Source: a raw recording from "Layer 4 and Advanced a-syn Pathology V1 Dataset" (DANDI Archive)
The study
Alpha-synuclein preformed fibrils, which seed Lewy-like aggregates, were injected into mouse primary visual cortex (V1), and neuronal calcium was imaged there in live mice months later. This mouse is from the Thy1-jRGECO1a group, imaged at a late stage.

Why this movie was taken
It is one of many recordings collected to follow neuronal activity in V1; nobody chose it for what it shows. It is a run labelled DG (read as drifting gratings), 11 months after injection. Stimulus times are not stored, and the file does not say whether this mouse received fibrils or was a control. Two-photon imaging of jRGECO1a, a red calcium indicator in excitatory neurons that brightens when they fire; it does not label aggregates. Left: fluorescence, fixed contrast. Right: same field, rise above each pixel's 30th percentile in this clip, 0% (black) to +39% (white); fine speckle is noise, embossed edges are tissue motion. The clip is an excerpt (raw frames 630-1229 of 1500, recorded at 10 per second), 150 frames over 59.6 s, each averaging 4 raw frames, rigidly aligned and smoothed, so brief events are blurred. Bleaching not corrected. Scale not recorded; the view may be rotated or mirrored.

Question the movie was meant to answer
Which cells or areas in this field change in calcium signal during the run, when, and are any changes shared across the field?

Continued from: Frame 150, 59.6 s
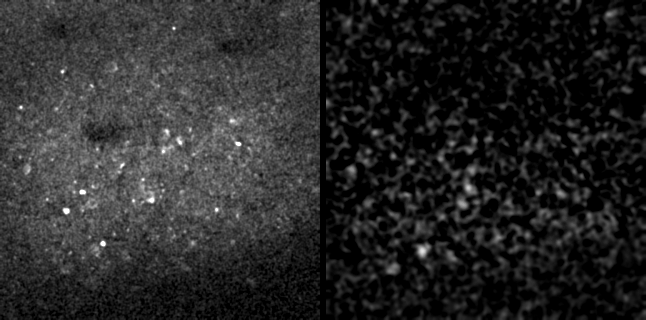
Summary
Excitatory V1 neurons admit calcium when they spike, brightening jRGECO1a, then pump it out. Strong signals here came from a small, changing set of neurons. The upper-right ringed neuron sustained plateaus up to about 5.6 s, at 13.2-14.4 s, 30.0-31.6 s and 33.6-34.8 s, probably through repeated spiking. The left-edge neuron burst repeatedly, including at 14.0-14.8, 25.2-25.6, 29.2, 31.6, 34.0-35.2, 38.0-39.2 and 58.4-59.2 s. Others joined in turn: a neuron near the top at 28.4-29.2 s, the lower right ring at 39.6 s, a cell right of the large ringed cell below centre at 40.8-42.0 s, a ringed cell among the left puncta at 42.0-42.8 s and again at 45.6-46.0 s, and a cell beside the punctum below centre at 54.8-55.6 s.

Weaker neuropil rises spread across the field about every four seconds, peaking near 1.6, 5.2, 9.6, 13.6, 17.6, 21.6, 25.6, 29.6, 33.6, 37.6, 42.0, 46.0, 49.4 and 53.6 s. Most lifted field fluorescence by roughly 3-12%. Somatic activity was sparser from 44 s. Slight tissue shifts, clearest near 34.8, 38.8 and 59 s, affect some individual readings.

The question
The movie answers most of this. Individual neurons change, mostly at staggered times: at 39.6 s the lower right ring dominates as the left-edge neuron fades. Shared changes also occur: the neuropil across the field rises and falls together on a four-second cycle, sometimes with several somata, as at 29.2 s and 46.0 s. The rise is larger where tissue is brighter and weaker inside the vessel shadow, so it is not uniform stray light.

The regular timing suggests grating presentation. A similar period, 3.9-4.0 s, appears in four other grating recordings from this mouse and two others, but not in one spontaneous recording from another mouse. Stimulus times are missing, so which grating drove which neuron, and how much firing was spontaneous, cannot be told. With treatment unknown, nothing can be attributed to synuclein pathology.

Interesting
First, the four-second neuropil rhythm persists even when few somata respond, as at 21.6, 49.4 and 53.6 s. In mouse V1, neuropil responses to moving gratings are more reliable than those of neighbouring somata (PMC5519560), which would explain this. Confidence is fairly high for the rhythm and moderate for its visual origin, since slight movement could still add to it. Stimulus, pupil and locomotion records, with a calcium-independent marker, would settle it.

Second, as the upper-right ringed neuron declined near 6.0 and 14.8 s, or just before it did at 34.8 s, a neuron to its right became active, but a different one each time. This suits changing stimuli recruiting different cells better than one fixed local sequence. Confidence is low; aligning firing to grating direction and comparing it with shuffled data would test it.

Third, many very bright puncta persisted without visible transients. In V1 neurons jRGECO1a forms bright puncta that co-localise with the lysosomal marker LAMP-1 (PMC4846379), and Thy1-jRGECO1a lines also accumulate it in lysosomes (PMC6181368), so lysosomal indicator is the likeliest identity, with age-related lipofuscin possible. They cannot be read as aggregates. Spectral imaging, unlabelled age-matched controls and matched histology for LAMP1 and phosphorylated alpha-synuclein could identify them.

